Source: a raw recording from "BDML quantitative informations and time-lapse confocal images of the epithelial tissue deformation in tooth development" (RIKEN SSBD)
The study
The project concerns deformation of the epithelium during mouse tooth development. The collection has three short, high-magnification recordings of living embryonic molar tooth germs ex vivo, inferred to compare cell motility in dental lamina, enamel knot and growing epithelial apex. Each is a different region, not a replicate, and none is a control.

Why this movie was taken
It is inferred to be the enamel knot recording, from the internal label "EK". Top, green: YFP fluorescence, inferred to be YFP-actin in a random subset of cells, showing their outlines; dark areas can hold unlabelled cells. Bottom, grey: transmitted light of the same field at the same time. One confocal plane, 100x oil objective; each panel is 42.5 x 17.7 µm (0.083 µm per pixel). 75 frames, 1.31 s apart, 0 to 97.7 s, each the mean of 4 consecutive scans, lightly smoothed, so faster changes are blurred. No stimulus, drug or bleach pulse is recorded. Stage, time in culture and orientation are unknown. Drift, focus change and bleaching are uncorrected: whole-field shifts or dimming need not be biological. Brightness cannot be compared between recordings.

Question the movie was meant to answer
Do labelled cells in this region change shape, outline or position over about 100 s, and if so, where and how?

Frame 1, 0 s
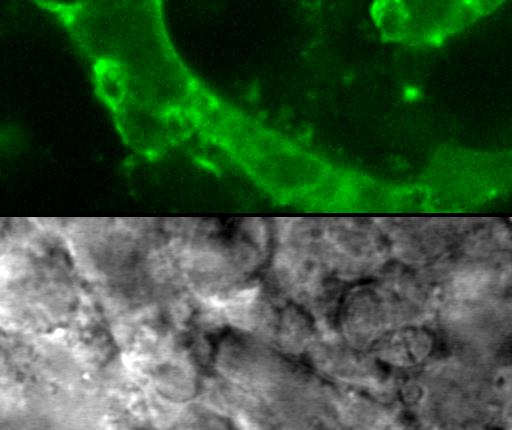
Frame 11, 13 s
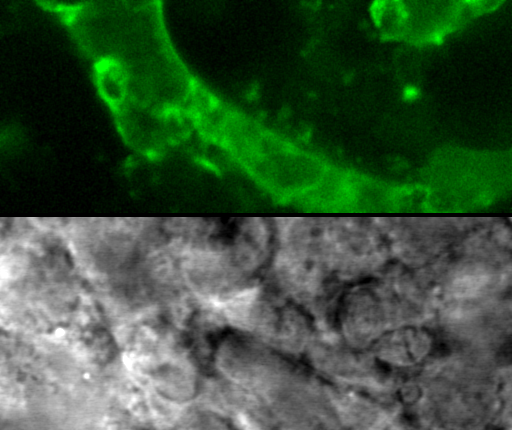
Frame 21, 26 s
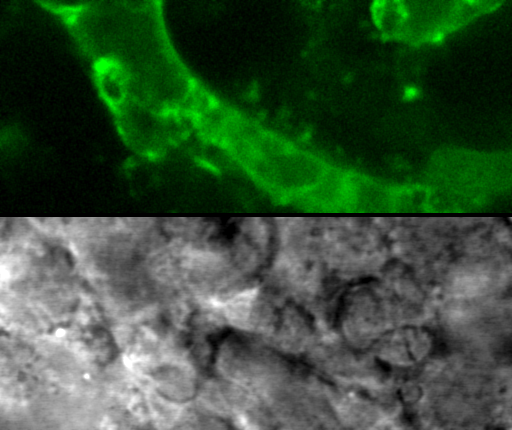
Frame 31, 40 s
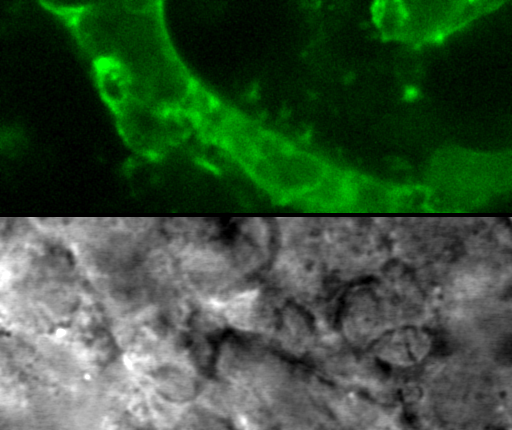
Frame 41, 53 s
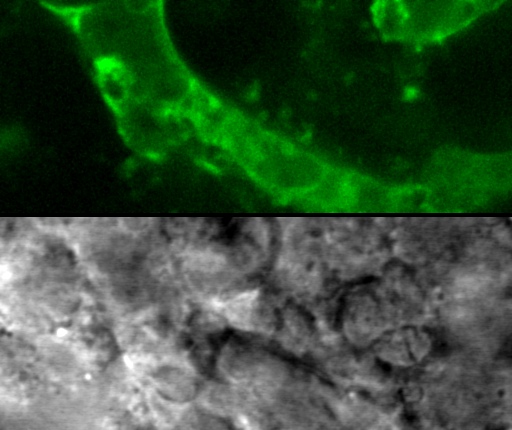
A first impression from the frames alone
Compact, rounded refractile bodies lie beside the target of the travelling actin spot. Seen: transmitted light shows a round body of roughly 4-5 µm, a neighbouring bean-shaped body with an internal bar, and a smaller ring below them. They persist throughout, and the fixed actin spot projects within about 1-2 µm of the first two. The notes treat this area only as unlabelled neighbours. Established: enamel knot cells can die by apoptosis, and epithelial neighbours can engulf fragments. Inference: these could be apoptotic bodies, and the fixed and travelling actin spots could belong to a process reaching toward one of them. Ordinary nuclei or small cells seen end-on remain possible.

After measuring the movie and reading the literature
Round bodies near an actin-tipped cell process
In one recording of a living mouse tooth germ, two rounded bodies sit unchanged for 98 seconds about two micrometres from the bright tip of a neighbouring cell's short process, but nothing recorded shows that they are dying or being eaten.

What would decide this, namely a death marker, a DNA dye, depth sections or a longer film, is missing, so the identity of the bodies is untested. What is seen is one group of three bodies in one movie.

Beneath the upper right labelled cell, transmitted light shows a round profile of about 4.3 x 4.8 µm, a bean of about 4.7 x 3.2 µm with one dark bar, and a ring of about 1.8 µm. They persist, shift by no more than about 0.1 µm, and change no more than 7 of 8 control areas. The fixed actin spot lies 1.7 µm from the bean and 1.9 µm from the round body. That is not remarkable: 26% of the dim area is as near to one of them.

Two parts of the description need correcting. The bodies are not unusually refractile. And the space is not simply unlabelled: a dim YFP process, roughly 2.5-2.9 µm wide and 4 µm long, runs from the labelled cell to the fixed spot from the start. Its left edge is less distinct than its right. The travelling spot moves inside it and by frame 73 is 1.5 µm from the fixed spot, but still 2.7 µm or more from both bodies.

I found no sign that the process engages them. Neither of two bodies has a complete actin rim, whereas two of two actin rings in labelled cells do by the same measurement. Neither body is displaced, and the fixed spot dims by 38%. The bean is faintly brighter in YFP than its surround, which hints at the same plane, but 1.7% of shifted placements match it and the round body fails.

Averaging and projection matter. Each frame is a smoothed mean of four scans, so quick contacts would be blurred, and transmitted light mixes depths, so nearness could be projection and refraction could imprint the dim YFP. Neither is likely to create bodies visible in every time block.

Enamel knots do die by apoptosis, and fragmentation has been filmed in the earlier initiation knot, but nothing here shrinks, blebs or breaks up. Sizes fall in the range of the one labelled nucleus measured, itself threshold-dependent. Against the ordinary reading, the packing is unusual and the bean is not dimmer than its surround, as that nucleus is. I put ordinary nuclei or cell profiles at about 65%, dying cells without visible engulfment 20%, vacuoles or debris 10%, active reaching 5%.

The likely source paper (PMC5010284) reports low enamel knot motility; the passages read do not mention these bodies. Epithelial arms on dying cells are known in zebrafish. A weak lead.

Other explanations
1) Apoptotic bodies or a dying cell, without visible engulfment; about 20%. For: enamel knots die by apoptosis; compact bodies plus a small ring; dim YFP or autofluorescence in the bean. Against: no shrinkage, blebbing or fragmentation seen in 98 s, no unusual refractility; death marker untested, stage unknown.
2) Apoptotic bodies that the labelled process is reaching for; about 5%. For: the process ends in a position-stable actin spot 1.7 µm from the bean, and a second spot moves toward that tip. Against: nearness at chance level, no cup or complete rim, no displacement of the bodies; the travelling spot stays 2.7 µm or more from both; the process is there from the start; the fixed spot dims from 251 to 156 (38%), more than the bean (21%), so there is no sign of actin building up at the contact.
3) Vacuoles or culture/adenovirus-damage debris; about 10%. No direct evidence either way.
Depth is a separate question that cuts across all of these: the bodies may lie above or below the YFP plane, so that the nearness is projection. Transmitted light sections poorly in depth; the bean's weak YFP match favours the same plane, the round body's failure does not, and refraction could imprint either.
Drift, focus change or bleaching as the source of the bodies is excluded by their persistence and position.

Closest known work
Nearest: PMC5845891 (opened): TUNEL and active caspases-3, -7, -9 in the apoptotic primary enamel knot at E15. Same: death in the enamel knot. Differs: fixed, marker-proven, no process.
PMC5010284 (opened): likely source; low enamel knot motility; bodies not mentioned in passages read.
PMC8126415 (opened): live mouse molar, nuclear fragmentation in the earlier initiation knot; nuclear reporters, no engulfing process reported in passages read.
PMC8250436 (opened): review; debris removed by macrophages and surviving ameloblasts, phagocytosis suggested for odontoblasts.
PMC13522565 (opened): live epithelial arms and phagocytic cups on labelled apoptotic cells in zebrafish, with conservation in mouse trophectoderm; here target label and cup are missing.
PMC8085119 (opened): mouse blastocyst cells engulf apoptotic neighbours, shown with TUNEL and membrane stains.
Left as new: only an undescribed, unidentified group of bodies near a process in one movie; no new biology is shown.

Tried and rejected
Chance-nearness test, added at checking: 26% of the dim area lies within 1.8 µm of a body, so the nearness carries no weight. Engulfment by actin rim: 0 of 2 bodies, 2 of 2 positive controls; patches north-west and south-east of the round body are as bright as its inside, but they include separate puncta. The small ring could not be tested because it overlaps a bright labelled cell edge. Same-plane test: suggestive for the bean, negative for the round body; placements overlap, so 1.7% is not a formal p value. Circle score on transmitted light: saturates on texture in 3 of 3 movies, no use made. First registration script failed, replaced. Before frame 37 the first tracker locked on the fixed spot's flank and the second stays on the cell edge, so the travelling spot's start is approximate.

